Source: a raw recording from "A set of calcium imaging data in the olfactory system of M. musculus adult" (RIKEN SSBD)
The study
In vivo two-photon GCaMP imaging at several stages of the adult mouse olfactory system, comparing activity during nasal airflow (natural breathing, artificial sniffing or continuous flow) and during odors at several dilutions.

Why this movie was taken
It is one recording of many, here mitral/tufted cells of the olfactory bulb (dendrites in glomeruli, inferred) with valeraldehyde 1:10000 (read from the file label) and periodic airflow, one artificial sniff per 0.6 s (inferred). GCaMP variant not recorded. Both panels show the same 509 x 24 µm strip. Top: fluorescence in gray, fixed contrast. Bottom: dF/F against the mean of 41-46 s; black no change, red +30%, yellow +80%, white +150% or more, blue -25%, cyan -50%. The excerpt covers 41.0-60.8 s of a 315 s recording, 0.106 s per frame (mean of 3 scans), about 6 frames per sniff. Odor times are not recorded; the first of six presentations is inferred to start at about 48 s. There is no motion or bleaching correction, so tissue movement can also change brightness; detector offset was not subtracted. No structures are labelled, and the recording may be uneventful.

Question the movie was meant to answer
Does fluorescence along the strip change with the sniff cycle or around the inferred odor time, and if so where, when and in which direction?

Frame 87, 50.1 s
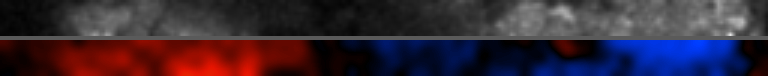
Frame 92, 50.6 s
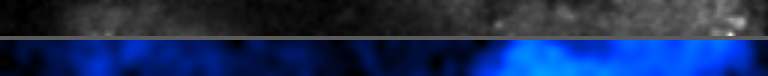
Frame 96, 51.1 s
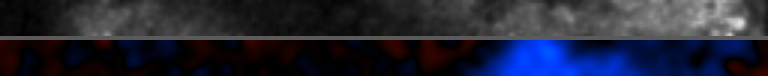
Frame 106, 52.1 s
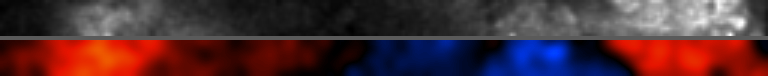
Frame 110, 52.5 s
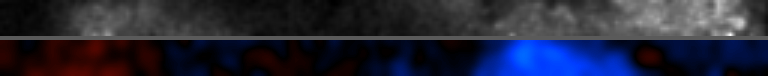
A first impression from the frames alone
Strong excitation turns into suppression lasting more than 10 s, below the pre-odor inter-sniff floor, while the neighbor keeps cycling. Seen: after two bursts of about 70-110% above its mean, calcium falls to about 30-35% below by 50.6 s. Pre-odor troughs were only about 12% below. The sniff-averaged level is still about 10% low at 60 s, while the middle of the broad zone cycles at its usual size. Inference: the pre-odor trough was not a calcium floor, so these dendrites probably had tonic activity or tonic input that is now withdrawn. The faint patch was excited at least as strongly and was not suppressed, so strong excitation alone does not predict this. Candidate causes are glomerulus-specific presynaptic inhibition, adapted axons, lost tonic drive or after-hyperpolarization; a simple after-hyperpolarization fits the long duration poorly.

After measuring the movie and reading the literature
After one strong response, one patch dims for seconds
After one brief strong response attributed to an odor, the calcium signal in one of three strongly excited patches of the mouse olfactory bulb fell about a third below its earlier level and was only partly restored ten seconds later, while neighboring tissue kept following each sniff.

What could not be tested comes first: there is one burst in one movie, no repeat, no air-only control, no structural or axonal channel, and odor times are unrecorded. The finding is a description of one event.

In that event the description is right. Before the burst, bright regions of the strip brighten with each sniff, every 0.599 s. Near 48.9 s two sniffs evoke strong bursts in the left patches and in the right territory, made of the rounded compartment and the adjoining edge. The rounded compartment then drops to about 35% below its earlier mean in gray values, or 26% in the raw dF/F panel, and remains 11-15% low at the end. All 17 later troughs lie below the lowest of 13 earlier ones. One-cycle means never re-enter the pre-burst range. Lateral movement cannot do this: a one-pixel shift changes the rounded mean by 0.1%.

Only 1 of 3 strongly excited territories is clearly suppressed. The 6 suppressed column blocks all lie in the right territory; none of 10 weakly or non-excited blocks is. The 'edge of the broad zone' was itself excited. The broad-zone middle cycles as before, but the bright far-right zone also slips by 2-7%. One left patch dips for about two sniffs, then shows up to threefold sniff modulation. Its fractional burst was larger than the right territory's, but its absolute rise was not, so strong excitation predicting opposite outcomes is only suggestive.

Does this reveal lost tonic activity? In the rounded compartment the burst decays in 0.25 s, so weaker sniff transients explain about 5 of 33 lost units in a linear model. That favors a lost sustained component. The edge fit is unstable, and mean and modulation shrink to similar fractions, 65% and 61%, as calcium-independent dimming would also give. Tonic calcium is therefore plausible, not shown.

I favor, at about 50%, reduced excitatory drive to one territory through sensory adaptation or presynaptic inhibition. Direct inhibition of the dendrites and indicator dimming each keep about one fifth. The nearest opened paper, PMC8059884, reports glomerulus-specific suppressive and biphasic glutamate responses, with calcium suppression usually accompanied by glutamate suppression, but scored only to 0.5 s after odor. Suppression after excitation is thus a known kind of result; what is left is the 10 s duration after a brief burst. I found no report of that, but the search was limited and the probable source paper, Iwata et al. 2017, could not be read. The decisive check is the remaining five presentations in the same 315 s recording.

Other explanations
1. Inhibition of the dendrites themselves, recurrent or self-inhibition, including after-hyperpolarization (about 22%). For: suppression tracks excitation pixelwise (-0.70 inside the compartment); delayed self-inhibition scaling with firing is reported (PMC4801895). Against: that paper measured 8-100 ms after the stimulus, not 10 s; 2 of 3 excited territories lack lasting suppression.
2. Calcium-independent dimming, by acidification of the indicator or blood absorption (about 20%). For: mean, trough, peak and modulation fall to 65, 68, 66 and 61%, close to uniform scaling. With an added black level of 10-40 units the mean ratio becomes 0.68-0.76 while modulation stays 0.61, so the scaling is not exact. Against: the two left patches show no lasting drop despite larger fractional bursts; but their absolute rise was smaller (120 and 107 units against a clipped, at least 136), so this argument is weaker than it looks. The fall was complete within about 1 s of the last burst, fast for a vascular change (established knowledge).
3. Slow spontaneous or brain-state change (about 5%). Against: no pre-burst drift (-0.02%/s) and onset right after the burst. For: only 7 s of pre-burst record, shorter than the suppression; small slow falls elsewhere.
4. Movement or focus (under 3%). Lateral shift tested and too small; axial shift cannot be excluded directly, and the match to the mean image was lowest (0.85 against 0.95) when suppression was deepest, as a true change of brightness pattern would also give.
5. Bleaching, clipping or display (under 1%): partial recovery, stable neighbor; clipping is confined to the burst.
Separate open point: odor timing is unrecorded, so this could be suppression during, not after, odor. The left patch's enhanced sniffs could be lingering odor.

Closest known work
Nearest: PMC8059884, Dynamics of Glutamatergic Drive Underlie Diverse Responses of Olfactory Bulb Outputs (opened, passages read). Same: glomerulus-specific suppression and excitation-plus-suppression (biphasic 26/748, purely suppressed 54/748 glomerulus-odor pairs, glutamate); M/T calcium suppression usually with glutamate suppression. Differs: suppression was scored only to 0.5 s after odor offset. Left as new here: only the roughly 10 s duration below the inter-sniff level after a two-sniff burst, in 1 event.
PMC4801895 (opened): firing falls after excitation of the parent glomerulus, scaling with activity; optogenetic, 8-100 ms window.
PMC4585128 (opened): reduced glomerular odor responses after 30 s odor, assigned to distal OSN adaptation; tests later odor responses over minutes.
PMC13116878 (opened): glomerulus-specific basal calcium depending on OSN spiking and airflow; no post-odor fall in passages read.
PMC7304284 (opened): D2 and GABA-B presynaptic inhibition, cites dopamine release lasting tens of seconds; but in its own slices D2 receptors did not mediate inhibition of terminals onto external tufted cells.
PMC6597857 (opened): GCaMP-visible M/T suppression per inhalation, also to clean air, dependent on baseline activity.
PMC7378796 (opened): sniff-locked GCaMP in M/T cells; no post-odor suppression in passages read.
PMC11908152 (opened): excitation and suppression across concentrations in M/T glomeruli; aftermath not covered in passages read.
PMC5719977 (opened): mitral cell adaptation to background odor; no matching aftermath in passages read.
PMC3610170 and PMC7329849 (opened): no match for the terms searched, and no relevant passage, respectively.

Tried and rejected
Phase cross-correlation failed on an unsupported argument, replaced by a correlation search. Lateral shift, bleaching, clipping and display rejected as main cause. Sniff summation alone rejected in a linear model, firmly for the rounded compartment only. Mean against modulation could not separate lost calcium from dimming. My earlier pixel correlation of -0.93 over x 480-660 is partly a mask effect, because that window includes tissue that was not excited; inside the compartment it is -0.70, and absolute loss follows resting brightness at -0.91; in the left patches the relation is absent (-0.13). My earlier claim that the left patches were excited at least as strongly holds for fractional change only. Excerpting cannot create the drop, but hides recovery and repeats and makes the 41-46 s baseline short. Averaging 3 scans and smoothing blur about 0.1 s and a few um, so could spread the edge, not produce 10 s suppression. The strip is a single plane per the record, with no projection stated. The literature search ended at the limit (a check refused).

